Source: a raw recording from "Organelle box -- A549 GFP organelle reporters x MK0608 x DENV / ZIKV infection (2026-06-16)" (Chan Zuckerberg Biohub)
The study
Live A549 human lung adenocarcinoma cells carrying one GFP organelle marker and one mCherry virus reporter are imaged in 3D on a spinning-disk confocal, with or without dengue or Zika virus, and with MK-0608 (an inhibitor of viral genome replication) or DMSO vehicle.

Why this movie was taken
It is one of 16 fields of the Zika virus plus 30 uM MK-0608 well; uninfected and vehicle wells were filmed for comparison. Nobody chose it for what it shows. Top left: GFP-G3BP1, a stress granule marker (maximum projection, perhaps not the full cell depth). Top right: label-free phase, one plane. Bottom left: mCherry pAL17, a ZIKV translocation sensor; from general knowledge, not the record, such sensors sit on the endoplasmic reticulum and enter the nucleus once cut by viral protease. Bottom right: merge, GFP green, mCherry magenta. 0.353 µm per pixel. Four frames, 0, 6, 12 and 18 h after the first, which came a few hours after virus was added; dose not given. Cells can move, divide or detach unseen between frames. Gamma 0.7, fixed contrast; bright parts can saturate. No bleaching, drift or focus correction.

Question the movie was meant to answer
In virus-exposed cells given MK-0608, do the distributions of G3BP1 and the sensor, and the cells themselves, change over 18 h, and if so how?

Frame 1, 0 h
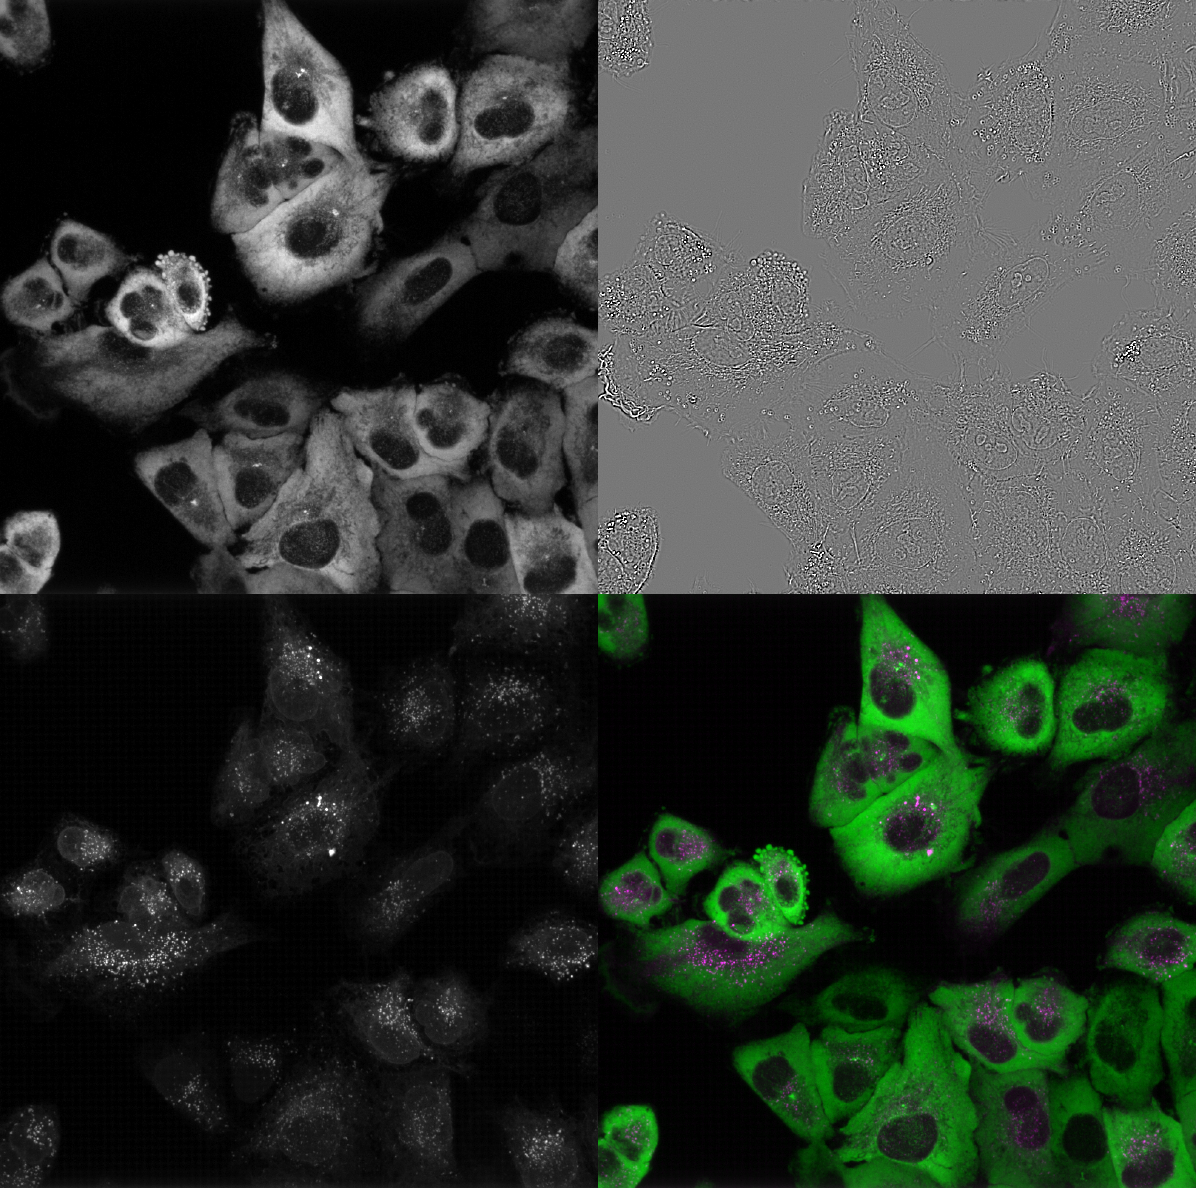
These are A549 lung epithelial cells carrying two reporters of different steps in infection. G3BP1 is a cytosolic RNA-binding protein that condenses with stalled mRNAs into stress granules when translation initiation is blocked; in other work, Zika and related flaviviruses often dampen this response (PMC6613768). The pAL17 sensor should stay on ER membranes until Zika protease, made from translated viral RNA, frees its mCherry to enter the nucleus. MK-0608 blocks genome copying, so incoming genomes can still be translated but protease should stay scarce. The experiment asks whether this keeps the sensor out of nuclei and the cells healthy.

A few hours after virus addition, most cells look unstressed: G3BP1 fills the cytoplasm smoothly and is excluded from nuclei. Many cells have one or several bright spots beside or over the nucleus; uninfected wells show the same spots, so they belong to this reporter line rather than to infection. The sensor shows a faint perinuclear, net-like haze and many juxtanuclear puncta, probably lysosomes holding acid-resistant mCherry. Most nuclei are dim, and the weak tint and rims of a few also occur in uninfected cells, so there is no clear cleavage yet. Most cells are spread, several with lobed or multiple nuclei; one compact cell is covered in G3BP1-filled blebs around an intact nucleus. It is not in mitosis, but live uninfected cells carry similar blebs, so it may be re-spreading or mildly stressed rather than dying.

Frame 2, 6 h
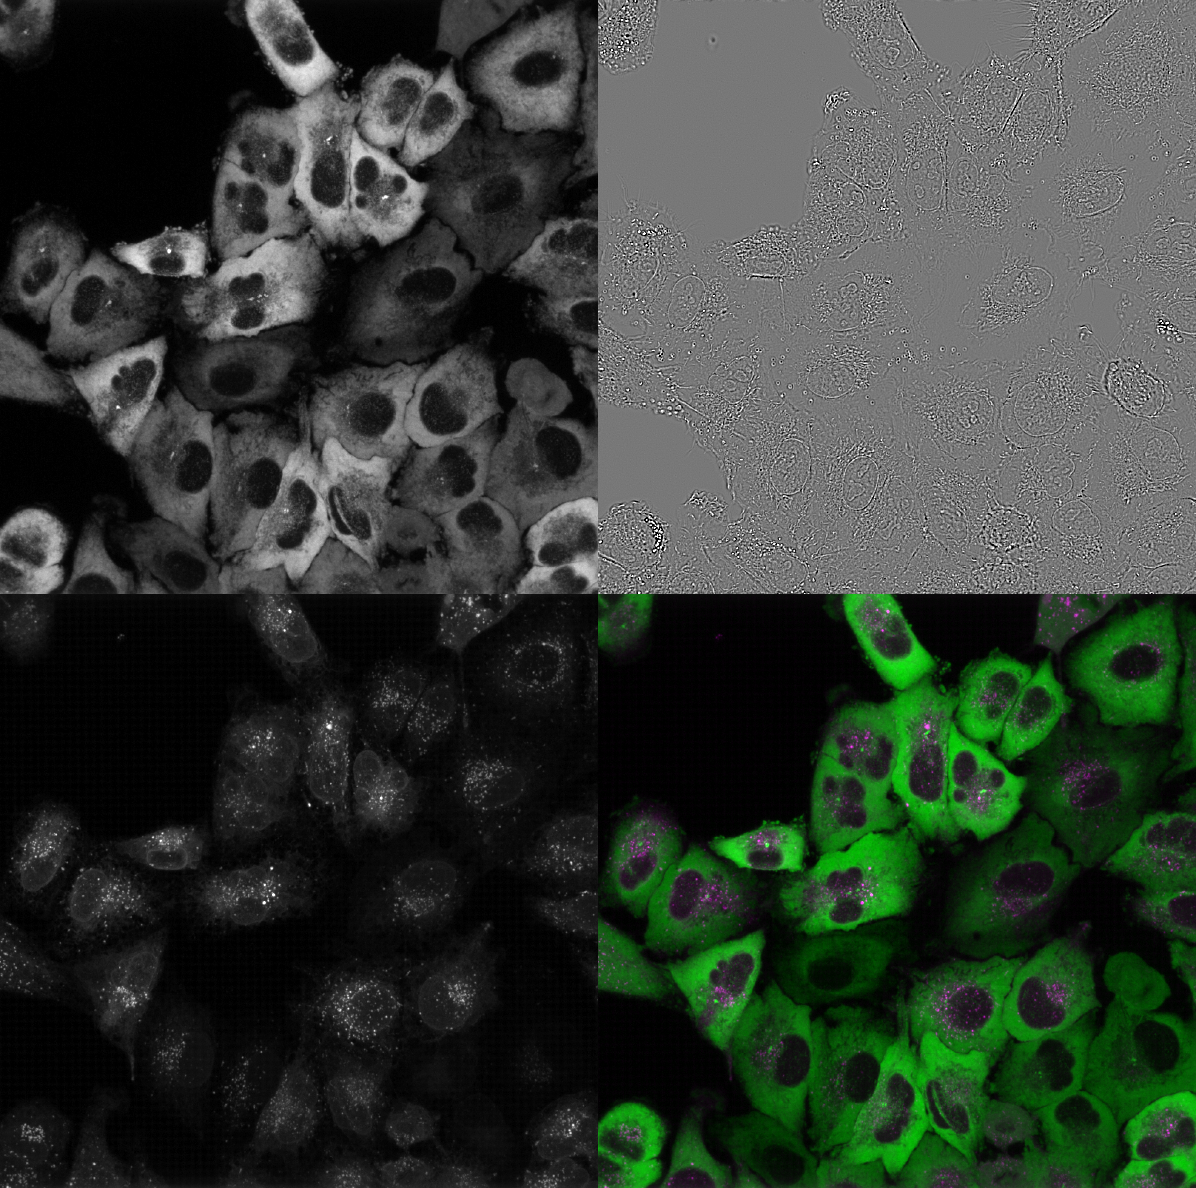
The cells keep crawling, dividing and packing together without a broad stress-granule response. They spread from about 58% to 68% of the field, closing the central gap but leaving a large bare area. Division probably contributes: two rounded neighbours low in the sheet have lost their dark nuclei and hold small condensed masses, as expected late in mitosis, and another rounded, sensor-poor cell without a clear nucleus is probably mitotic too. Two compact, similar neighbours at the upper edge could be daughters, but six hours is too long to trace them. G3BP1 remains smooth in the cytoplasm and excluded from nuclei. The spots, one or a few per cell beside the nucleus or between its lobes, increase only about as much as the cells do, unlike the many scattered granules expected when translation stalls. They coincide with sensor puncta little more than chance would give in such a crowded region, so they are probably not simply lysosomes.

The sensor still sits in perinuclear puncta, and faint rims around several nuclei fit retention in the nuclear envelope and ER. No nucleus fills convincingly beyond what uninfected cells show, so protease activity is not evident, though it may simply be too early or few cells infected. The blebbing cell cannot be identified for certain, but a compact, G3BP1-rich cell with fewer edge blebs lies near its old position and may be the same cell, now spreading.

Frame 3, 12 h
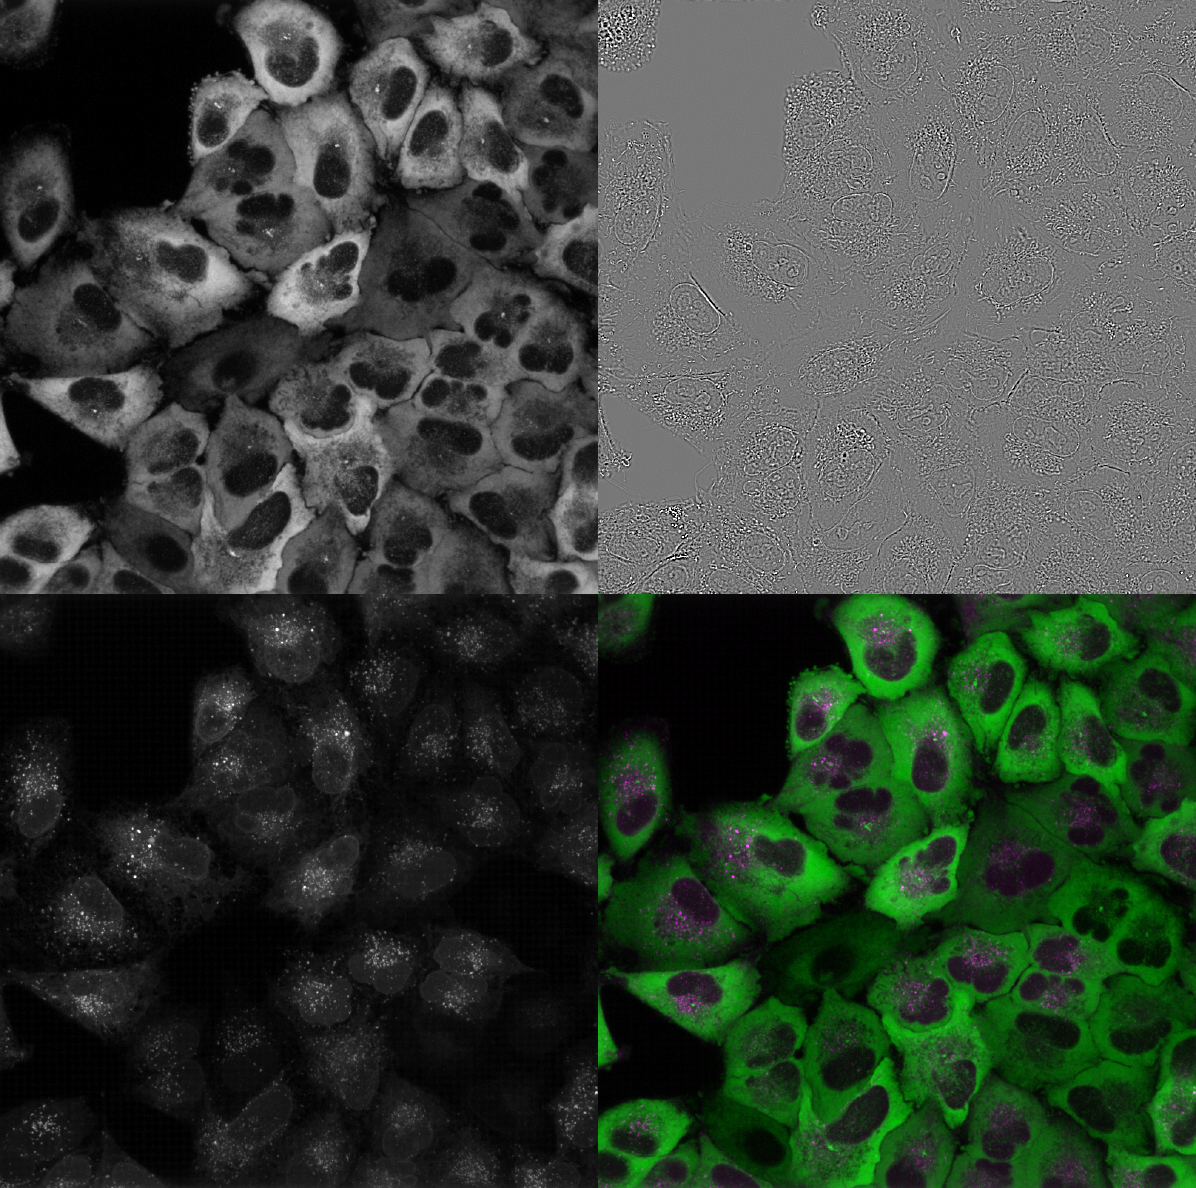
The cells are still cycling and spreading, now over about 80% of the field, so neither virus nor drug has stopped growth here. Two sensor-rich neighbours at 6 h seem to have been replaced by four smaller cells with similar puncta and lobed nuclei, probably two divisions. Near the earlier rounded cell lies a sensor-poor pair, which supports mitosis rather than detachment for that cell, though the six-hour gap prevents tracing. Elsewhere, cells flatten and press together as the sheet fills in.

G3BP1 remains diffuse and cytoplasmic, with only one or a few perinuclear spots per cell, so translation is probably not broadly stalled.

The sensor stays in perinuclear puncta, but some nuclei may be starting to fill. In the group of four and a few other cells, the nuclei are smooth discs about twice as bright as the thin cytoplasm beside them. That alone is weak evidence: one of their presumed parent nuclei was nearly as prominent at 6 h, and an occasional uninfected nucleus is too. Across the field only about 7% of measurable nuclei exceed twofold, against 1 to 3% in uninfected fields. In an infected field given vehicle, about two fifths do so by this time, and G3BP1 granules have formed in many cells. The comparison fits MK-0608 holding back protease by blocking genome replication, although one field per well cannot exclude fewer infected cells.

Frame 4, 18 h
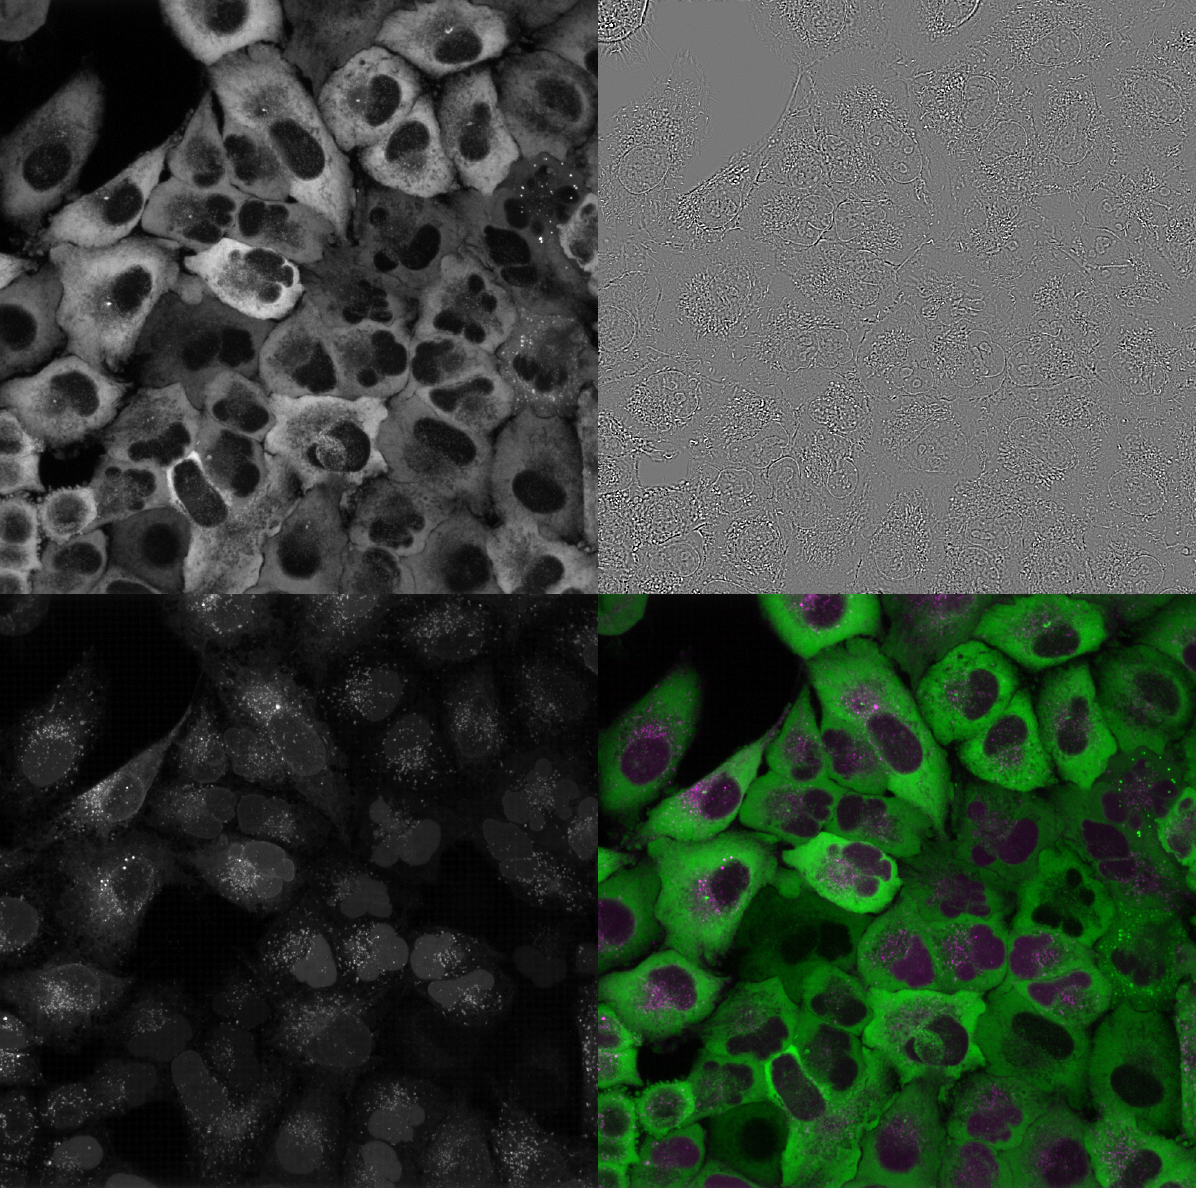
Many cells are now releasing the sensor's mCherry into their nuclei, the first convincing sign of Zika protease activity. In the sensor-rich group of four, evenly filled nuclei are more than half again as bright as at 12 h and about four times as bright as the cytoplasm beside them, while the puncta persist. Several neighbouring lobed nuclei fill too. Across the field about a third of measurable nuclei clearly outshine their surroundings, against 4 to 7% in uninfected fields at the same time, with or without drug, so drug, crowding and time alone do not explain it. Some sensor-poor cells stay dark, but one shows a weak, clear nuclear fill. The discs at 12 h were therefore probably early cleavage. An infected vehicle field was already strongly filled at 12 h, so MK-0608 seems to have delayed and weakened protease production rather than prevented it, perhaps through incomplete inhibition or translation of incoming genomes.

G3BP1 now forms many scattered bright granules in at least two cells, consistent with stress granules and locally stalled translation. Both have filled nuclei, and no such scattered pattern is seen in the uninfected fields, so the granules probably follow infection. Most sensor-filled cells still keep G3BP1 diffuse, so release does not require granules. Most cells remain spread; a few small, rounded, spiky cells beside the remaining gap have intact nuclei, so they are not in mitosis and resemble small blebbed cells in uninfected wells.

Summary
Two reporters follow different steps of infection. G3BP1 condenses into stress granules when translation stalls. The pAL17 sensor should stay on the ER until Zika protease frees mCherry to enter nuclei, and MK-0608 should limit protease by blocking genome copying. Over 18 h the A549 cells crawled, spread and probably divided, covering about 58% of the field at first and 88% at the end. To 12 h, G3BP1 stayed diffuse in the cytoplasm with one or a few perinuclear spots, which uninfected cells also have, and the sensor stayed in perinuclear puncta, probably lysosomal, with faint haze and rims. At 12 h a few nuclei were about twice as bright as nearby cytoplasm, too few and too weak to call alone. By 18 h about a third of measurable nuclei, often lobed, clearly outshone nearby cytoplasm, as expected if mCherry had been released. Puncta persisted, so most of that pool did not visibly disperse. At least two cells, both with filled nuclei, then had many G3BP1 granules. The sheet stayed largely spread and crowded, with a few small, rounded cells.

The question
Largely answered for timing, partly for cause. The sensor's distribution changes: nuclei lack convincing filling at 0 and 6 h, are borderline at 12 h and fill in many cells at 18 h. Two uninfected fields, one with MK-0608 and one with vehicle, show no such rise (4 to 7% of nuclei at 18 h), so the filling goes with virus. An infected vehicle field had more than half its nuclei filled by 12 h, and two more fields of this well match the later onset, so MK-0608 appears to delay and weaken the response without abolishing it. In other work, a related dengue sensor started entering nuclei about 8 h after infection (PMC9640912). G3BP1 changes only in a minority here, with scattered granules at 18 h; they are absent from the uninfected fields and already common in the infected vehicle field at 12 h. Cells become more numerous and crowded without widespread death, though some losses could be missed. The movie does not show protease or viral RNA directly, and one well per condition with six-hour gaps allows no rates or dose comparison.

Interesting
1. The two granule cells at 18 h do not share one reporter level: one was already dim in G3BP1 at 12 h, the other is nearer typical, and brighter neighbours have none. High G3BP1 can itself drive granules, so overexpression is an unlikely cause. Both nuclei are filled with mCherry, which links granules to infection; viral RNA sensing is a possible trigger. Other work found stress granules in only about 10% of Zika-infected cells (PMC6613768). Granules are clear, their identity is moderately likely, and the cause is unproven. Test with endogenous TIA1 or eIF3 staining, viral RNA FISH and cycloheximide, which should dissolve true stress granules.

2. Lobed or multiple nuclei are present from 0 h and common at 18 h, often with sensor puncta in the clefts. Uninfected cells show them as well, with and without drug, so neither virus nor MK-0608 is needed. They could reflect failed division or a crowded organelle hub indenting the nucleus. The shapes are clear, an increase is uncertain. Test by counting lobes against cell density and filming every few minutes with a DNA dye.

3. One cell at 18 h has a round, G3BP1-positive body with a bright rim pressed into its nucleus. Uninfected, drug-treated cells have similar rimmed nuclear indentations, so it is probably not viral. It could be an engulfed cell, a cytoplasmic invagination or overlap in projection. The indentation is clear, its origin a guess. Test with the original z-stack plus membrane, lamin and LAMP1 markers.

